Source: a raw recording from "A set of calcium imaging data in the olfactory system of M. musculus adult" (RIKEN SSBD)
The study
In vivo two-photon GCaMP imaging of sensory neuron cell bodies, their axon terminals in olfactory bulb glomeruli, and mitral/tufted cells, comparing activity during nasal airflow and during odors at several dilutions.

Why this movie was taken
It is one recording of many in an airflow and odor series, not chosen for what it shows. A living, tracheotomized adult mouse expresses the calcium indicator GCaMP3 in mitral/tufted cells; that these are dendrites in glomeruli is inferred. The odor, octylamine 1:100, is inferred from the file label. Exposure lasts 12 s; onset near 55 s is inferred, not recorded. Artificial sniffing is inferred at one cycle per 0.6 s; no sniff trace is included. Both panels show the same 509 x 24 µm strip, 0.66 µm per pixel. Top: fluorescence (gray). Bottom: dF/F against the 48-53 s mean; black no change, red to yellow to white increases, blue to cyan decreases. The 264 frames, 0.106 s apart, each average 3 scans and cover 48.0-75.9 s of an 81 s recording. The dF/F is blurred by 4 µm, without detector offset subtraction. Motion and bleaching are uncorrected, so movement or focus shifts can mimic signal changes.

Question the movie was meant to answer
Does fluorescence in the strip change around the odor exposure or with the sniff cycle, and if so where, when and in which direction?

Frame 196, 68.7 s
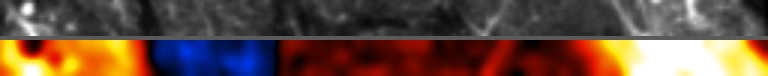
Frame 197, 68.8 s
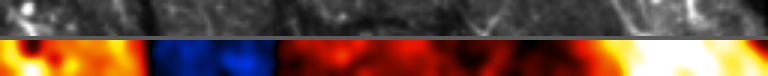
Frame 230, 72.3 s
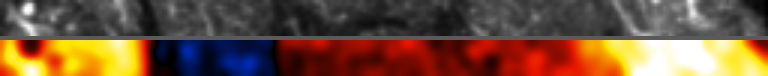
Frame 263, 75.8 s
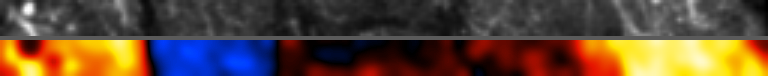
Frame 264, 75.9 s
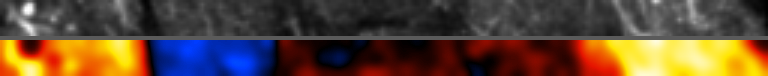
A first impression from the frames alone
Sniff pulses nearly vanish after odor offset while the calcium level climbs again. The notes measure pulses of about 34% during odor, which shrink after about 67 s and almost vanish while the mean climbs from about 55% to 80%. The sheets show the tuft still strongly raised at 75.9 s. Indicator saturation is an unlikely cause, because this tuft pulsed clearly at similar or higher levels during odor. Airflow continues, since the broad region still pulses. Inference: the dendrites change from a sniff-following to a tonic mode, through odor held in the mucus, prolonged transduction current, or self-sustained dendritic or network excitation. The second climb is hard to explain by passive clearance alone.

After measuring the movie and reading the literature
Sniff rhythm fades after odor; calcium stays high
When the odor stops, one patch of mouse olfactory bulb dendrites keeps nearly its full calcium signal for several seconds but loses most of its sniff-by-sniff pulsing, in all four repeat recordings of one field.

In the glomerular layer each artificial sniff normally delivers odor in packets, and dendrites of mitral and tufted cells follow with a calcium pulse. The question was whether the tuft at the left end stops following sniffs after the odor ends while its calcium stays high and climbs again.

The first part holds in four of four recordings of one field. Locked to the 1.67 Hz sniff rhythm, the tuft pulsed by 88-99% of baseline in the last four seconds of odor, and by 2-9% three to eight seconds after odor end, below its 16-18% before odor. The mean level hardly changed: 208, 173, 190 and 213% late in odor, then 214, 174, 190 and 201%. Allowing the rhythm to change frequency still gives only 8-12%. The tuft had swung through these same levels during odor, so the indicator was not saturated. Sniffing continued, because one neighbour pulsed by 36-47% just after odor end and another kept about 59-83% of its airflow pulse. Registering the images changed nothing, and three-scan averaging is the same throughout.

The second part is weaker. The climb is clear in two recordings, weak in one and absent in one, and is confined to the tuft's right side; the bright neurite on the left only declines. In two recordings it parallels recovery in neighbours, suggesting shared release from inhibition. All four decline before the clip ends. The behaviour is also not unique: the region at the other end of the strip loses its pulses while its level rises, four of four.

The cause is untested. The best explanation, at about 60%, is that retained odor, or a slowly ending current in sensory neurons, drives the glomerulus steadily once packets of fresh odor stop. The rebound, lasting activity and lasting suppression in neighbours fit slow clearance. Against it, one neighbour still pulses strongly in the same seconds, and passive retention does not predict a climb. Self-sustained excitation in the bulb (about 25%) cannot be separated without imaging sensory terminals. Altered airflow at valve closure (about 10%) cannot be excluded without a sniff trace; another neighbour's pulses fell from 28-30% to 5-9%. There was no blank or other-odor control.

The likely source paper could not be read. The nearest paper opened, PMC8059884, shows that glomerular input can be tonic or sniff-locked; PMC6597857 shows mitral excitation outlasting sensory input. Persistent discharge and odor afterimages are known by title only. What remains is a clean, repeatable change at odor offset, at constant level, of a kind already known.

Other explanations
1. Self-sustained mitral/tufted or glomerular network excitation (about 25%). For: mitral excitation can outlast sensory input (PMC6597857); the two parts of the left end have opposite time courses. Against: four repeats are closely alike and locked to offset. Not excluded.

2. Change in delivered airflow when the odor line closes (about 10%). For: B pulses are 5-9 after offset against 28-30 before odor. Against: D keeps 13-19 against 22-24 (about 59-83%), C pulses strongly until about +17 s, and the frequency holds. No sniff trace, so not excluded.

3. Indicator saturation (under 5%). Against: A swung from about 110 to 290 during odor and later sat inside that range.

4. Motion, focus or bleaching (under 5% for pulse loss). Against: registration changes nothing and the spot rim is steady. A small focus shift could still add to the climb: the spot's apparent area grew and its centroid moved about 1 px over the trial.

5. The climb is a shared rebound rather than a property of A. Main and _12: A tracks D (r 0.97, 0.82) and B (0.61, 0.77). _13 and _14: A does not track D (0.16, -0.21). Supported in 2 of 4.

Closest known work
NEAREST OPENED: PMC8059884 (passages), glutamate imaging on M/T dendrites. Same: tonic glutamate without respiratory modulation in some glomerulus-odor pairs, inhalation-locked in others; one glomerulus can do either for different odorants; some responses return slowly after offset. What is left as new: one glomerulus going from locked to tonic at odor offset while holding its level, not described in the passages read.

PMC6597857 (passages): artificial inhalation; mitral excitation can outlast any sensory input, often beyond 4 s. Differs: single inhalations.

PMC6045664 (passages): sensory-axon GCaMP3 signals decay with a time constant near 4.7 s. Differs: no sniff-cycle analysis in the passages read.

PMC3610170 (passages): M/T GCaMP2 sniff-triggered responses; offset responses can follow sniff bursts. Here sniffing is artificial.

NOT OPENED: PMC3761593 (Patterson 2013, odor afterimage), not in the open collection; Matsumoto 2009 (odor-induced persistent discharge of mitral cells), reference title only. By title these are the closest precedents and could remove the remaining novelty.

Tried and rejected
Saturation: rejected by level matching. Stopped sniffing: rejected, C and D still pulse. Pulses hidden by a frequency change: rejected, a 1.40-1.95 Hz search still gives 8-12 against 91-106. Lateral motion: rejected by registration. Three-scan averaging: 0.106 s is under a fifth of a sniff and is the same before and after offset, so it cannot create the change. Excerpting: the clip ends at 75.9 s of 81 s and before return to baseline, so final recovery is unseen, but the pulse loss lies well inside it. Climb as a constant property of the whole tuft: rejected. Uniqueness to A: rejected, E behaves similarly. Exact decoding of the colour panel: not done; a rough RGB check agrees.

